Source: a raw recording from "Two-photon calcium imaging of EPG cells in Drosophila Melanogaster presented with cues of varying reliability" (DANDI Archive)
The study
Head-fixed Drosophila walk on an air-supported ball during volumetric two-photon imaging of EPG (head-direction) neurons, with a vertical stripe and/or wind as direction cues. It asks how cue reliability shapes the head-direction signal and how cues are combined and learned.

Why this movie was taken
It is one recording of many, across flies and cue blocks; nobody chose it for what it shows. Adult female fly 42 (60D05/GCaMP7f) has wind as its only direction cue, in closed loop (it moves with the fly's own turns), in a final block after stripe and wind were paired. GCaMP7f brightens with calcium, a proxy for activity. The protocerebral bridge runs across the frame; each half maps the full circle of directions. Top: fluorescence, mean of 12 planes. Bottom: same view, rise above each pixel's 20th percentile, smoothed, on a narrow scale (white = 45.4 raw units; top spans 11.38 to 473.4), so noise and leftover movement can show. 183 frames, 0 to 59.47 s, about 0.33 s apart, each averaging 3 volumes; rigid in-plane motion correction; bleaching uncorrected. The ball record, sampled every 1.5 s, stays within 1 degree of the starting heading. Fly and wind are not visible; spatial scale not recorded; the picture may be mirrored.

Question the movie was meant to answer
Where along the bridge is EPG activity, and does its position or strength change over the minute, given the fly's recorded heading?

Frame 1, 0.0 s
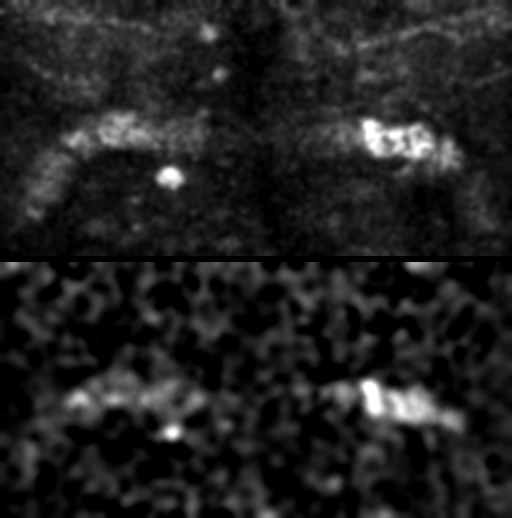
EPG neurons are the fly's compass cells. Each receives input in one wedge of the ellipsoid body and sends an axon to one glomerulus of the protocerebral bridge, so a single bump of activity around the ring appears twice here, once in each half of the bridge [PMC5440168]. In other work, recurrent excitation and broad inhibition sustain this bump, turning signals shift it, and sensory inputs anchor it to the world. Here wind alone supplies the anchor, after pairing with the stripe. With heading recorded as nearly constant, a well-anchored bump should hold its place, while drift would suggest a loose anchor or internal fluctuation.

At this moment EPG axons are most active in the middle glomeruli of both halves, tapering toward the midline and the lateral tips, as expected of one direction represented twice. One half is much brighter, and its calcium rise above baseline is strongest at the medial edge of its active patch; the other half shows a weaker, more diffuse rise. In this fly's stripe-only block, when the bump sits elsewhere, these same glomeruli rest at only about a third to two fifths of their brightness here and the two halves look nearly alike. The bright patches are therefore mainly sustained activity rather than uneven resting label, although expression or depth could still exaggerate the imbalance. The compact spot below the dimmer half lies outside the glomeruli and is equally bright in that other block, so it is possibly a cell body or neurite bundle that does not follow the compass. One frame cannot reveal stability, or which heading this is.

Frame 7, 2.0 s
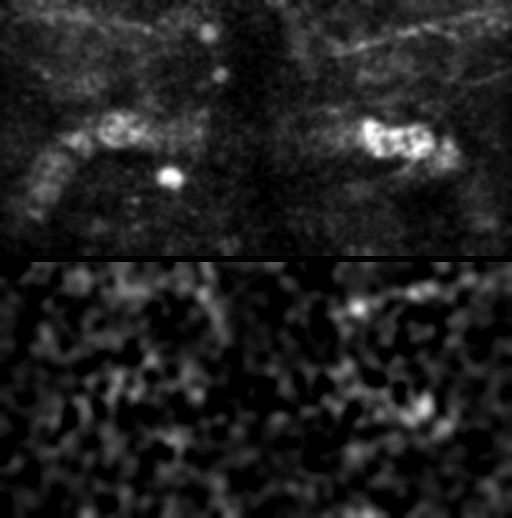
The EPG bump holds its place for these two seconds, as a compass should when heading is nearly constant: the same middle glomeruli stay brightest in each half of the bridge. What falls is the increment above baseline, strong at the start and faint in both halves by 2.0 s, a drop of only about a twentieth of the brighter core's fluorescence. Because sustained activity is part of that baseline, the active EPG neurons have probably settled toward their usual level rather than gone silent. The surrounding tissue and the spot below the bridge do not dim over the same two seconds, so bleaching or a focus change is a poor explanation.

From about 0.7 to 1.3 s the increment lies more medially in the brighter half and more laterally in the dimmer half. Both copies thus shift the same way along the bridge, roughly 7 degrees around the ring at 1.0 s, which fits a small bump excursion. Landmarks around the bridge move too little to produce it. By 1.6 s it has gone, so this is a brief wobble and not a new estimate; the initial peak at the medial edge was likewise transient.

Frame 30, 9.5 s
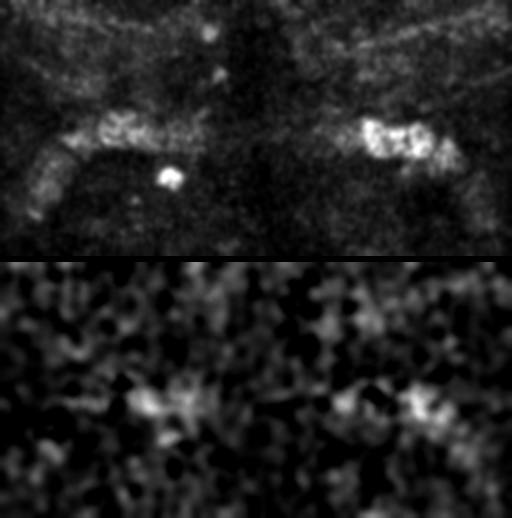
The compass keeps the same heading estimate: the EPG bump stays on the same middle glomeruli in both halves of the bridge, matching the nearly constant recorded heading. Around that stable peak, activity flickers. The increment above baseline returns in both halves by 2.3 to 3.3 s, sags near 5.2 s, when the brighter core is roughly a tenth below its level at 0 s, dips again by 8.2 s and is back at 9.5 s. The early fall therefore looks like part of this fluctuation rather than bleaching or a lasting settling.

The bump also rocks slightly. Between about 5.2 and 6.2 s what remains favours the lateral flank of the brighter copy and the medial flank of the dimmer one, the matched direction expected if the bump leans around the ring. Near 7.5 s weak rises favour the opposite flanks of both copies, and at 9.5 s the first pairing returns, with a medial rise in the brighter half that suggests slight broadening. These leans amount to ten degrees or less. Noisy recurrent input could produce them; landmarks around the bridge barely move, so residual tissue movement is a weaker explanation. Stability alone cannot show that wind is the anchor, since recurrent circuitry could hold the bump.

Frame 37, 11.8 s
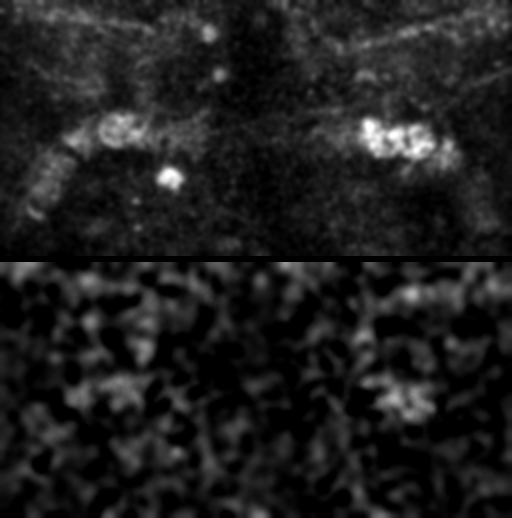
The EPG bump swells and subsides without moving around the ring. Activity above baseline builds in both halves of the bridge from 9.5 to 10.1 s, weakens by 10.5 s, and is patchy and faint at 11.1 to 11.4 s. A modest rise returns over the middle glomeruli of both halves at 11.8 s, so the compass keeps its heading estimate while its drive fluctuates.

At the 10.1 s peak, the strongest rise lies laterally in both halves, with a weaker band reaching medially in the dimmer one. A turn of the bump would shift the copies the same way along the bridge, so this weakens the earlier suggestion of a lean at 9.5 s. Left and right EPG neurons serving neighbouring wedges share recurrent input, so a brief common boost is plausible. In other work bump strength also varies with movement, but walking speed is unknown here. The spot below the bridge does not peak at 10.1 s, arguing against uniform brightening, though not against a local focus change.

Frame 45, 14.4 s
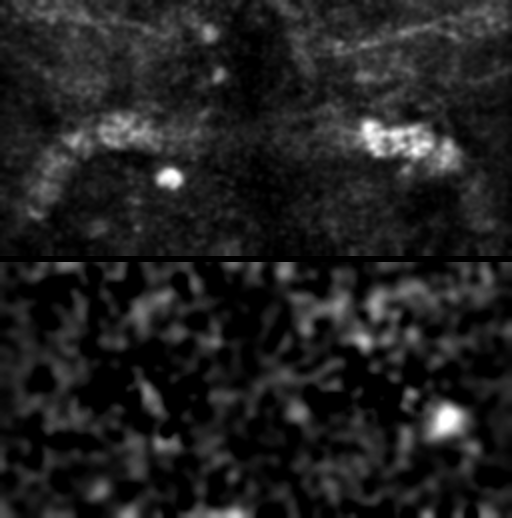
As drive in its centre drops, the EPG bump leans around the ring, first in both copies and then mainly in one. The middle glomeruli elevated at 11.8 s weaken, and by 13.4 s the brighter core lies about a tenth below its level at 0 s, though it remains brightest in raw fluorescence. At that moment its lateral glomerulus rises, while in the dimmer half the lateral flank dips and the part toward the midline rises weakly. Both copies therefore tilt the same way along the bridge, unlike the swelling at 10.1 s. The lateral glomerulus drops back by 14.1 s, then at 14.4 s shows the strongest focal rise of this interval, this time without a clear partner: the dimmer half sits near baseline.

Activity is probably being redistributed between adjacent wedges, with recurrent excitation favouring the flank while shared inhibition restrains the old centre. Recorded heading does not explain this, though its 1.5 s sampling could miss a quick turn and return. Because the 14.4 s flare is largely confined to one copy, this is an unsteady lean rather than a completed shift.

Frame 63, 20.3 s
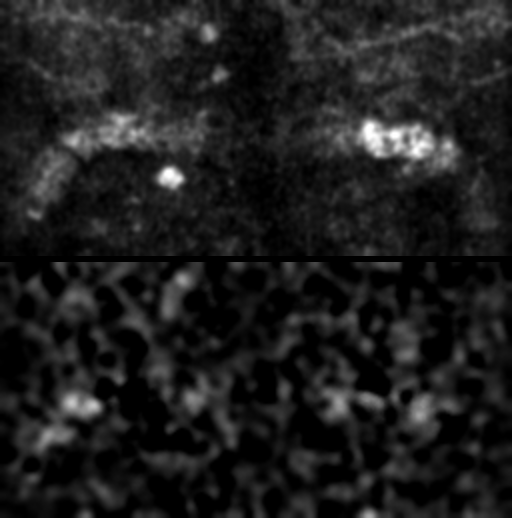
The EPG bump keeps leaning, on and off, for nearly two seconds before returning to its usual position. After the flare in the lateral glomerulus, the rise stays on the lateral part of the brighter copy at 14.7, 15.4 and 16.0 s, while the dimmer copy falls on its lateral flank and rises weakly from its middle toward the midline. The paired direction makes this a real though small redistribution around the ring, about ten degrees, rather than a flicker in one glomerulus. The same middle glomeruli remain brightest, so the compass keeps its heading estimate, consistent with the steady recorded heading.

The bump's drive then keeps fluctuating. Both copies rise modestly and more evenly at 16.3 s, and by 17.3 s the brighter core is at its lowest so far, some 14% below its level at 0 s, with little change in the other half. At 18.3 s only the medial edge of the brighter copy flares, with no matching rise in the other half. By 20.3 s the brighter copy's medial flank and the dimmer copy's lateral flank rise together, hinting at the opposite lean. Weaker rises on other parts of both copies also allow brief broadening, probably from noisy recurrent input around a stable centre.

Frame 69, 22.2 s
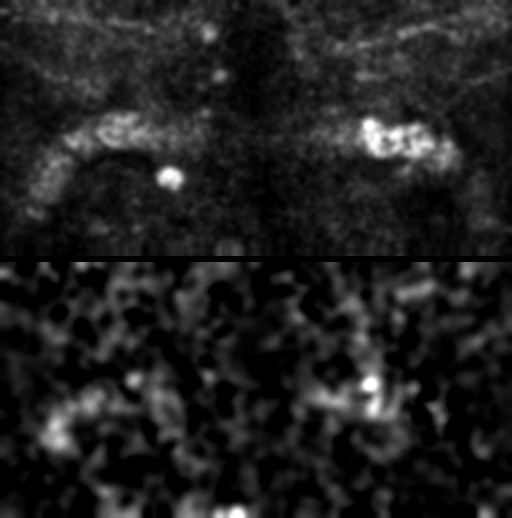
The EPG bump now leans around the ring for about two seconds, in the direction hinted at 20.3 s and opposite to the lean between 14 and 16 s. In most frames the brighter copy gains activity on its medial flank while the dimmer copy gains on its lateral flank, the paired change expected when adjacent wedges join the bump. The lean fluctuates: the brighter copy's lateral side also flares at 20.9 s, and both rises weaken at 21.6 s before returning by 21.9 s.

The middle glomeruli remain brightest in raw fluorescence, so the compass estimate is skewed or slightly broadened, by less than ten degrees, and not moved to a new heading. Recurrent excitation is probably sustaining a small bias from noisy input, since the recorded heading barely changes. The spot below the bridge shows no matching rise, and although fibres above the bridge brighten at 22.2 s, landmarks there move too little to account for a lean seen in both halves.

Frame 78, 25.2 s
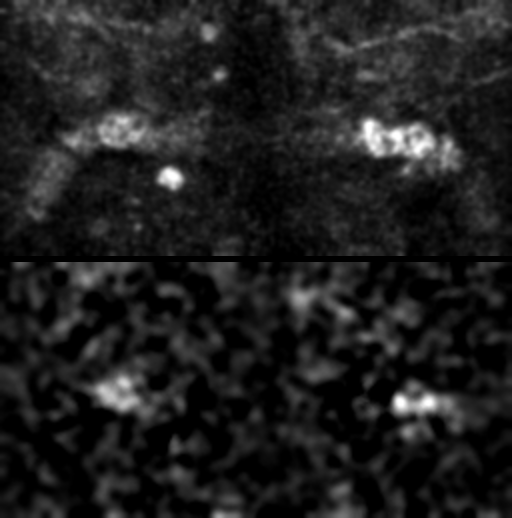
The EPG bump swells, then contracts and loses its lean around the ring. From 22.5 to 22.9 s activity surges in both copies, still biased medially in the brighter half and laterally in the dimmer one, about eight degrees around the ring in each. The surge eases at 23.2 s, then spreads at 23.5 s to include the brighter copy's lateral side, so neighbouring wedges are active together. By 24.8 s the dimmer copy is faint and the brighter copy's rise is smaller and lies laterally. At 25.2 s compact rises return on the middle glomeruli of the dimmer half and the middle-to-lateral ones of the brighter half, while the previously favoured flanks sit near baseline.

Both copies thus move the same way along the bridge, as expected if the bump recentres. Shared inhibition probably suppresses the flanks while recurrent excitation restores the centre; the steady recorded heading offers no turn to explain it. Only an edge of the spot below the bridge brightens at 22.9 s and its total does not rise, so the surge is better read as neural than as a focus change. The compass estimate has wavered, not moved to a new heading.

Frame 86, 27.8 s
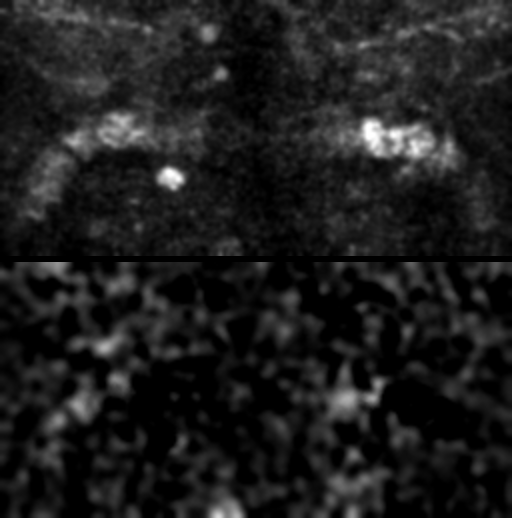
The EPG bump swells once more, tips briefly to one side, then loses strength and leaves a faint remainder off centre on the other. After weakening at 25.5 s, activity climbs to a peak at 26.5 s, when it spreads across neighbouring glomeruli of both copies. At 26.8 s it is still strong but more compact, weighted laterally in the brighter copy and toward the middle and midline in the dimmer one, a matched tilt. By 27.1 s the brighter copy's strongest rise is back at its medial edge, and by 27.4 s most of the increment has gone. The spot below the bridge does not rise at the peak, so a brief shared boost in recurrent drive is more likely than uniform brightening.

At 27.8 s the weak rises lie on the brighter copy's medial flank and the dimmer copy's lateral flank, while both centres show almost no increment. That matches the direction of the lean around 22 s, so the recentring at 25.2 s was only momentary. The ring may have a slight bias toward that side, exposed when central drive dips, although the tilt at 26.8 s ran the other way. The middle glomeruli remain brightest in raw fluorescence, so the heading estimate holds, as the steady recorded heading would predict.

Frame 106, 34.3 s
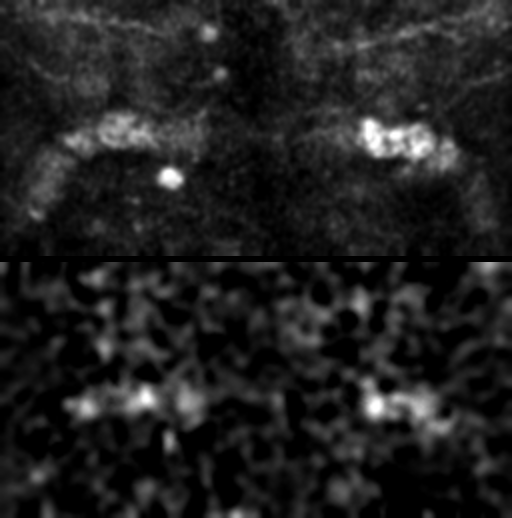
The EPG bump leans repeatedly toward one side of its usual position, tips weakly to the other, then broadens. At 28.8 s the brighter core drops to more than a tenth below its level at 0 s, with only a weak rise just medial to it. By 29.1 s the brighter copy's medial flank and the dimmer copy's lateral flank rise together. The pairing lapses and returns, clearest at 30.4 s and still present at 31.0 s, when a compact rise on the brighter copy's medial glomerulus accompanies one on the dimmer copy's lateral flank while the brighter copy's lateral core sits low. At 32.0 s the increment is weaker and lies laterally in the brighter copy and, more faintly, toward the midline in the dimmer one.

Both copies moving the same way, by roughly eight degrees at most, favours a real swing between adjacent wedges over independent flickers, and landmarks around the bridge barely shift. The reversal itself is weak and brief. By 33.3 s the brighter copy rises on both flanks, and by 34.3 s activity spans several glomeruli in both halves. Noisy input probably tips the recurrent competition between neighbouring wedges before shared drive recruits them together. The middle glomeruli stay brightest and recorded heading barely changes, so the compass wobbles without adopting a new heading.

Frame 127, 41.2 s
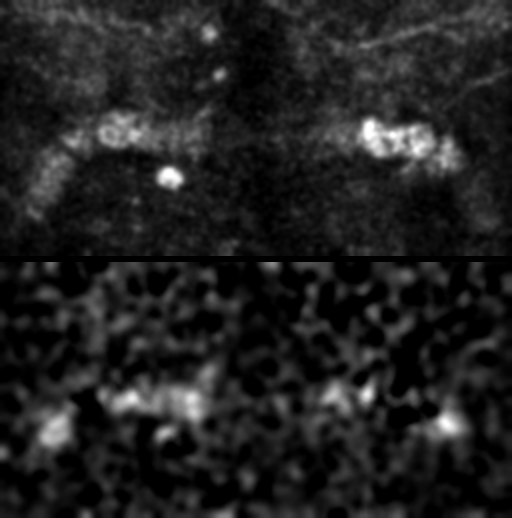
The EPG bump loses and regains central drive, then leans around the ring in the direction seen between 14 and 16 s. At 35.3 s activity fills the brighter copy. By 35.9 to 36.6 s the rise shifts outward to its lateral glomerulus, with a smaller medial remnant, while the dimmer copy gains toward the midline. The brighter core then bottoms out at 37.3 to 37.6 s with little activity on either flank. The middle glomeruli recover at 37.9 s and surge at 38.9 to 39.2 s, the strongest rise so far, about 8% above the core's usual level, with a smaller rise in the dimmer copy.

As the surge ends, from 39.5 to 41.2 s the brighter copy's rise lies mostly on its lateral side and the dimmer copy's from its middle toward the midline. Both copies therefore lean the same way, by about five degrees. At 41.2 s the brighter copy also rises just medially and the dimmer one has a separate lateral patch, so the bump is flatter as well. Recurrent competition between neighbouring wedges probably favours one flank once central drive falls; the spot below the bridge flickers only within its usual range. The middle glomeruli stay brightest in raw fluorescence and recorded heading is steady, so the heading estimate survives these changes of shape.

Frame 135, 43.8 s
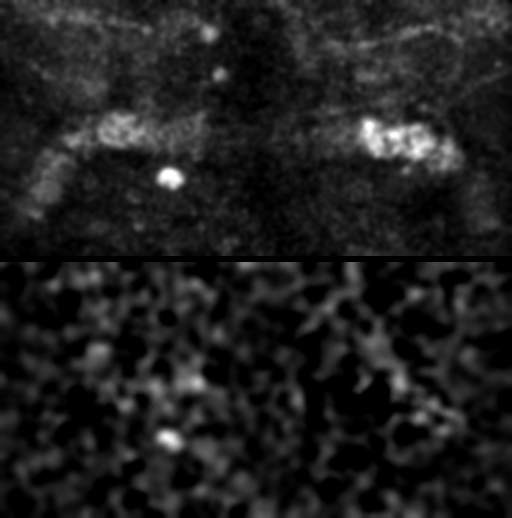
The EPG bump fills in, concentrates briefly on one side, then loses its extra drive without taking a new heading. At 41.5 s the brighter copy's two flanks surge together, and by 42.2 s the rise spans the glomeruli between them, so the split pattern at 41.2 s was short-lived. The dimmer copy stays raised toward the midline meanwhile, so a trace of the lean persists. Activity in the brighter core drops at 42.5 s, then rebounds at 42.8 s as an intense, compact rise in its medial part. The dimmer copy rises from its lateral arm toward the midline in that frame, so a matched lean is poorly supported.

From 43.1 s the pattern tips back: the dimmer copy's lateral flank falls while a weak rise remains toward the midline, and what persists in the brighter copy lies laterally. By 43.8 s little increment remains in either half. Recurrent excitation probably amplified a brief input that shared inhibition then curbed. The spot below the bridge is already bright at 43.1 s, before the final drop, so a small focus change cannot be excluded but does not match its timing. The middle glomeruli stay brightest in raw fluorescence, consistent with the steady recorded heading.

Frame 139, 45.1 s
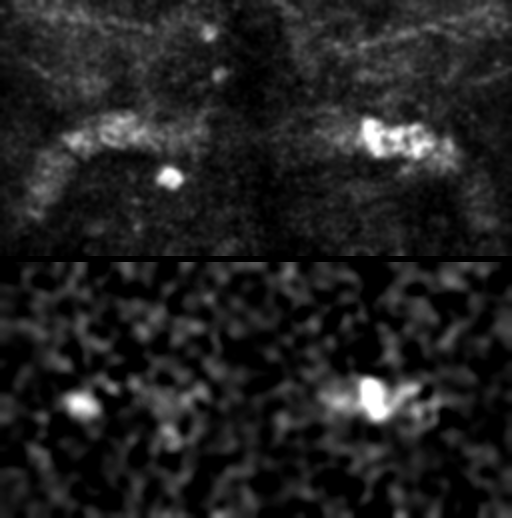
The EPG bump regains strength and leans around the ring again, in the direction seen around 22 and 31 s. The first attempt fails: at 44.1 s the brighter copy's medial edge and the dimmer copy's lateral flank rise together, but by 44.4 s the brighter copy's remaining rise is on its lateral side. The paired lean returns at 44.8 s, and at 45.1 s the brighter copy's medial glomerulus surges, with weaker activity on either side, while the dimmer copy's lateral flank stays elevated.

The repeated pairing supports a weak bias in the ring, with recurrent excitation probably amplifying noisy input to adjacent wedges. A small sideways tissue movement could mimic it, but the spot below the bridge stays in place and shows little rise at 45.1 s. Raw fluorescence is now weighted toward the brighter copy's medial end, yet the same group of glomeruli remains active. With recorded heading steady, this is a skewed estimate, not a new heading.

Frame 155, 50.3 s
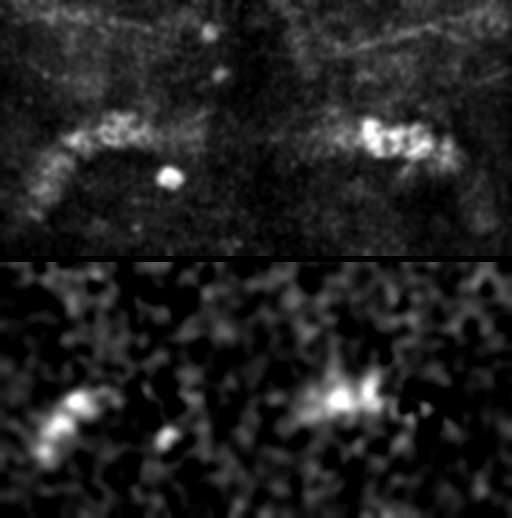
The EPG bump swings back through its usual position, then makes its largest lean so far, again toward the side favoured near 22, 30 and 45 s. The brighter copy's medial glomerulus stays elevated, with lapses, through 47.4 s, and at 46.7 and 47.4 s the dimmer copy's lateral flank and arm rise with it. By 47.7 s that lean has collapsed: the remaining rise lies laterally in the brighter copy and nearer the midline in the dimmer one. Activity then moves medially again in the brighter copy from 48.0 to 49.3 s, when it reaches the dimmer glomeruli medial to the core.

From 49.7 to 50.3 s those medial glomeruli and a long stretch of the dimmer copy's lateral arm brighten together, while the brighter copy's lateral core falls. At the peak, 50.0 s, both copies are displaced by about 17 degrees around the ring. Neurons in wedges beyond the usual centre are probably being recruited together, as in a real but partial shift. The spot below the bridge brightens modestly, but landmarks hardly move, and a focus change poorly explains a gain on one side of each copy with a loss on the other. The original glomeruli remain brightest in raw fluorescence, and with heading steady, this suggests internal drift tugging at the estimate.

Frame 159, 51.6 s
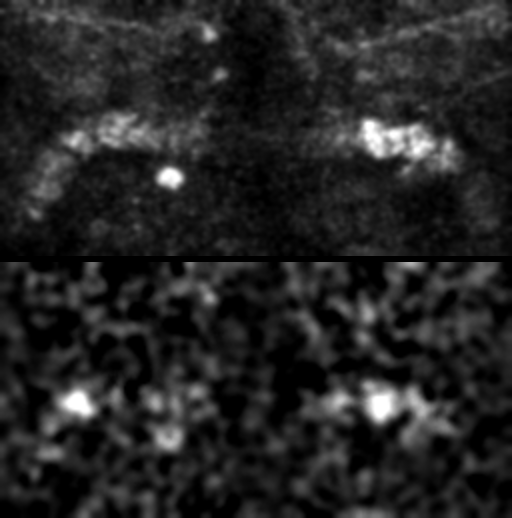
The EPG bump falls back from its broad lean toward its usual position within about a second, then keeps a narrower lean on the same side. At 50.6 s it still leans by about 12 degrees, but the brighter copy's strongest rise has moved laterally, from the dimmer medial glomeruli onto the medial part of its core, while the dimmer copy's long lateral rise has shrunk to its inner part, closer to the midline. By 51.0 s activity spreads across the brighter core, is weak in the other half, and the lean is only a few degrees. Both copies thus return the same way along the bridge. The lateral arm stirs again at 51.3 s, before compact rises form at 51.6 s on the brighter core's medial part and the dimmer copy's inner lateral flank.

The paired retreat supports the excursion at 50 s as real ring activity: the spot below the bridge stays bright throughout and is brightest at 51.6 s, after the bump has already returned, so it does not follow the movement. Recurrent excitation and shared inhibition probably pull the bump back, perhaps helped by wind input, which this movie cannot isolate. With heading steady, the compass drifted briefly and recovered.

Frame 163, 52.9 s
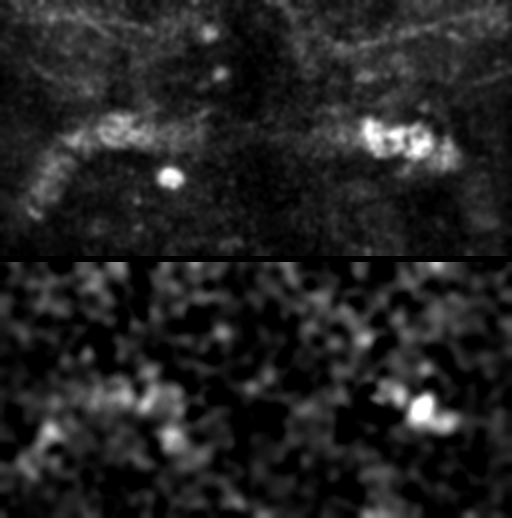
The EPG bump keeps its narrow lean for about a second, then tips to the opposite side of its usual position within roughly a third of a second. Both copies weaken at 52.0 s, but the same lean re-forms: the dimmer copy's inner lateral flank is strong again at 52.3 and 52.6 s, and the brighter copy's medial part peaks at 52.6 s, though its lateral glomeruli are already stirring. By 52.9 s those lateral glomeruli dominate while the medial edge falls to baseline, and the dimmer copy's rise moves to its middle and medial glomeruli, leaving only a weak lateral-arm patch.

This paired reversal is sharper than the weak swing near 32 s, with neighbouring wedges probably competing through recurrent excitation and shared inhibition. The spot below the bridge brightens again at 52.9 s, but it was equally bright at 52.0 to 52.3 s with the bump on the other side, and landmarks barely shift, so movement does not explain the tip. The same glomeruli stay brightest in raw fluorescence and recorded heading is steady, so the compass is rocking around its estimate rather than drifting away.

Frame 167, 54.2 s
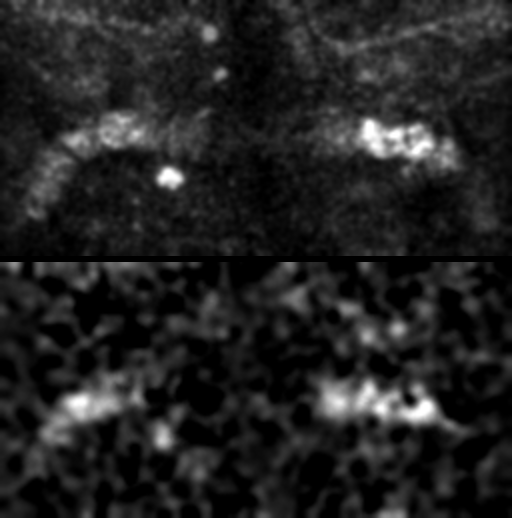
The EPG bump concentrates on the side it tipped to, loses its extra drive, then re-forms broader and leaning back toward the side favoured at 50.3 s. At 53.3 s the brighter copy has an intense, compact rise in its lateral glomeruli, paired with a compact rise on the dimmer copy's middle. By 53.6 s activity is spreading medially in the brighter copy, and by 53.9 s both rises are weak. At 54.2 s the brighter copy's rise runs from its lateral core into the dim glomeruli medial to it, while the dimmer copy's rise now sits on its inner lateral flank.

Because the lateral core stays active, this is broadening plus a lean rather than a clean shift. The dip in drive probably relaxed shared inhibition, letting neighbouring wedges rejoin as excitation recovered. The fibres above the brighter half look sharper at 54.2 s, so a focus change may contribute. The same glomeruli remain brightest in raw fluorescence, consistent with the steady recorded heading.

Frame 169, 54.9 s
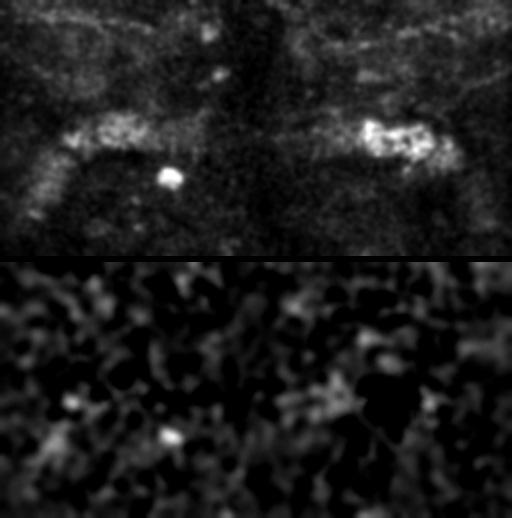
The EPG bump sharpens its lean for one frame, then loses its extra drive within about a third of a second. At 54.6 s the brighter copy's rise is concentrated on its medial core and the dim glomeruli next to it, with only a small lateral patch left, while the dimmer copy tightens into a compact rise on its inner lateral flank; both copies are displaced by about nine degrees around the ring. By 54.9 s the brighter core has dropped below its usual low level. Faint rises remain medial to it and on the dimmer copy's lateral arm, so what is left still leans the same way.

Shared inhibition or a lapse in recurrent drive probably cut the peak, leaving the weakly active flanks exposed, as at 27.8 s. The spot below the bridge is about as bright before the drop as after it, so a focus change is not the obvious cause. The core still dominates raw fluorescence: the bump has weakened modestly, and the compass keeps its heading estimate.

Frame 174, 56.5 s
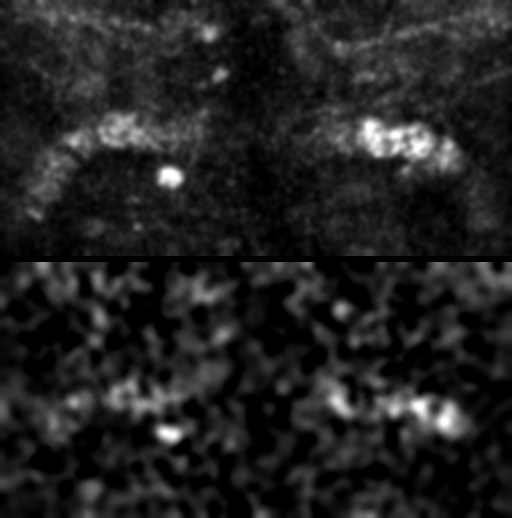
The EPG bump loses its leftover lean, goes nearly quiet, then rebuilds with its weight on the opposite side of its usual position. At 55.2 s the dimmer copy's lateral arm and the dim glomeruli medial to the brighter core are still raised together while that core stays low, so the flank activity outlasts the collapse at the centre. By 55.5 s only faint patches remain. Activity returns across the brighter core at 55.9 s, and at 56.2 s it concentrates in the lateral glomerulus, with no clear partner in the other half. By 56.5 s the rise spans the brighter copy from medial flank to lateral end, strongest laterally, and the dimmer copy joins from its middle toward the midline.

This is broadening plus a tilt, probably recurrent excitation rebuilding from a low point at which noise can decide the favoured side. The spot below the bridge also brightens at 56.2 and 56.5 s, and fibres above change, so focus may contribute. The core stays brightest in raw fluorescence, consistent with steady heading.

